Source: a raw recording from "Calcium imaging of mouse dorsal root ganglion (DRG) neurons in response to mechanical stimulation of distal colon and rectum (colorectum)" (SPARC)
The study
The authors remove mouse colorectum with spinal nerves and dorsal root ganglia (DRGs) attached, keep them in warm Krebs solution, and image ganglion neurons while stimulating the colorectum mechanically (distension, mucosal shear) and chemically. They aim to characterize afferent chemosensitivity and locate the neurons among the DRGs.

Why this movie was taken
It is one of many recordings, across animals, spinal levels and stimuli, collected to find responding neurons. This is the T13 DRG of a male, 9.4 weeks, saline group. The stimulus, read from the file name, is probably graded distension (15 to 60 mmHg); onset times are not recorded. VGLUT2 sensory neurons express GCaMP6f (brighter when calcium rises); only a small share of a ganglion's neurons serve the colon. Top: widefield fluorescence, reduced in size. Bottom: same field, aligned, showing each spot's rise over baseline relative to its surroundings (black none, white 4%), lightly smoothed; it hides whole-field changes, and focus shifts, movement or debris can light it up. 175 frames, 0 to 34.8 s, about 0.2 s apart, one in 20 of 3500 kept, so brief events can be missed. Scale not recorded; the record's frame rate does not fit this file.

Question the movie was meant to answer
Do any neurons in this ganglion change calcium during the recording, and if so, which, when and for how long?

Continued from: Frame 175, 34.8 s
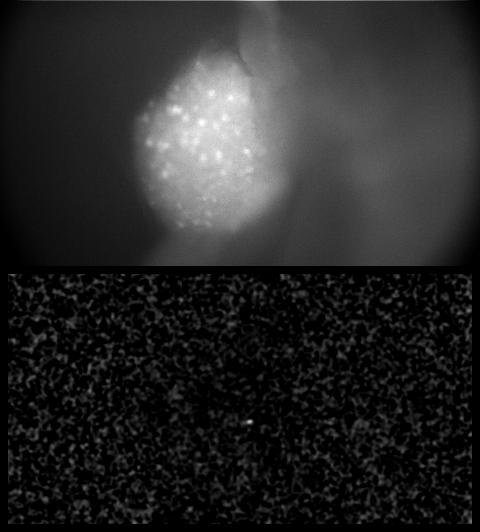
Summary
Thoracic ganglion somata report spikes arriving from peripheral endings: voltage-gated calcium channels open, GCaMP6f brightens, then pumps and buffers restore calcium. A small nerve-trunk-side event at 2.4 to 4.8 s came first. Meanwhile an upper-pole neuron began a slow calcium ramp, detectable from about 2.5 s, steepening after 6 s and levelling by about 10.2 s at some 20% above its starting brightness; it declined only to about 16% by the end. From 9.4 s a lower-pole neuron discharged strongly, peaking at 11.0 s and clearing its calcium by about 14.2 s. A separate neighbour, two to three soma widths nearer the pole, gave eight short pulses between 13.0 and 25.6 s. A far-margin neuron gave six between 13.0 and 21.4 s, partly summing, and an interior cell fired once at 20.0 to 22.4 s. The nerve-trunk-side cell rose again from 32.6 s, at the same spot as at 2.8 s, and was still raised at the end.

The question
Yes, at least six neurons very probably change calcium. The clearest are the lower-pole neuron (9.4 to about 14.2 s; frame 11.0 s), its neighbour (pulses at about 13.0, 13.8, 15.6, 16.6, 18.6, 20.2, 24.2 and 25.6 s), the far-margin neuron (13.0, 14.4, 15.6, 17.4, 18.8 and 21.4 s; frame 19.0 s) and the interior cell (about 2 s from 20.0 s). The upper-pole cell has the largest change (about 2.5 s to the end). It was hidden at first because it lay below a baseline set by its later brightness. The ganglion moved by less than a tenth of a pixel-scale detail, neighbouring somata stayed constant, and the light gained there was not lost from its surroundings, so refocusing is unlikely. The nerve-trunk cell (2.4 to 4.8 s and 32.6 s onward) is small and beside a bright, unchanging soma, but very probable. Missing stimulus times and uncertain frame timing leave cause and absolute durations open.

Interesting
1. Firing patterns differ: one large discharge, repeated pulses and a long plateau. In a lumbosacral version of this preparation, each pressure step lasted 5 s, low-threshold afferents answered all four steps and high-threshold ones the upper three, and single spikes recovered in 1 to 2 s (PMC6513768). The pulsing cells could therefore be firing one or a few spikes at a time, but none of the patterns here clearly follows such a ladder. I am confident that the patterns differ, but not why. Repeating the stimulus with logged pressure, then silencing the colonic nerve, would test this.

2. In a second recording of the same field, labelled mucosal shear, the strong lower-pole cell discharged again (about 8.4 to 17 s), and its neighbour gave isolated pulses from the start and a large burst from about 29 s. The far-margin and nerve-trunk cells gave no clear response. The strong cell may be a colonic afferent sensitive to both stretch and shear, whereas the neighbour's scattered pulses suggest some spontaneous firing. My confidence is moderate for the first and low for the second. Stimulus-free control recordings would separate them.

3. The upper-pole cell ramps for about 8 s and barely recovers in the next 24 s, unlike any other responder, and no such ramp appears at its place in the shear recording. Sustained firing, slow calcium entry or a stressed cell could do this; I cannot choose. Analysing all 3500 frames for single-spike steps on the ramp, or a calcium-insensitive reference dye, would show which.

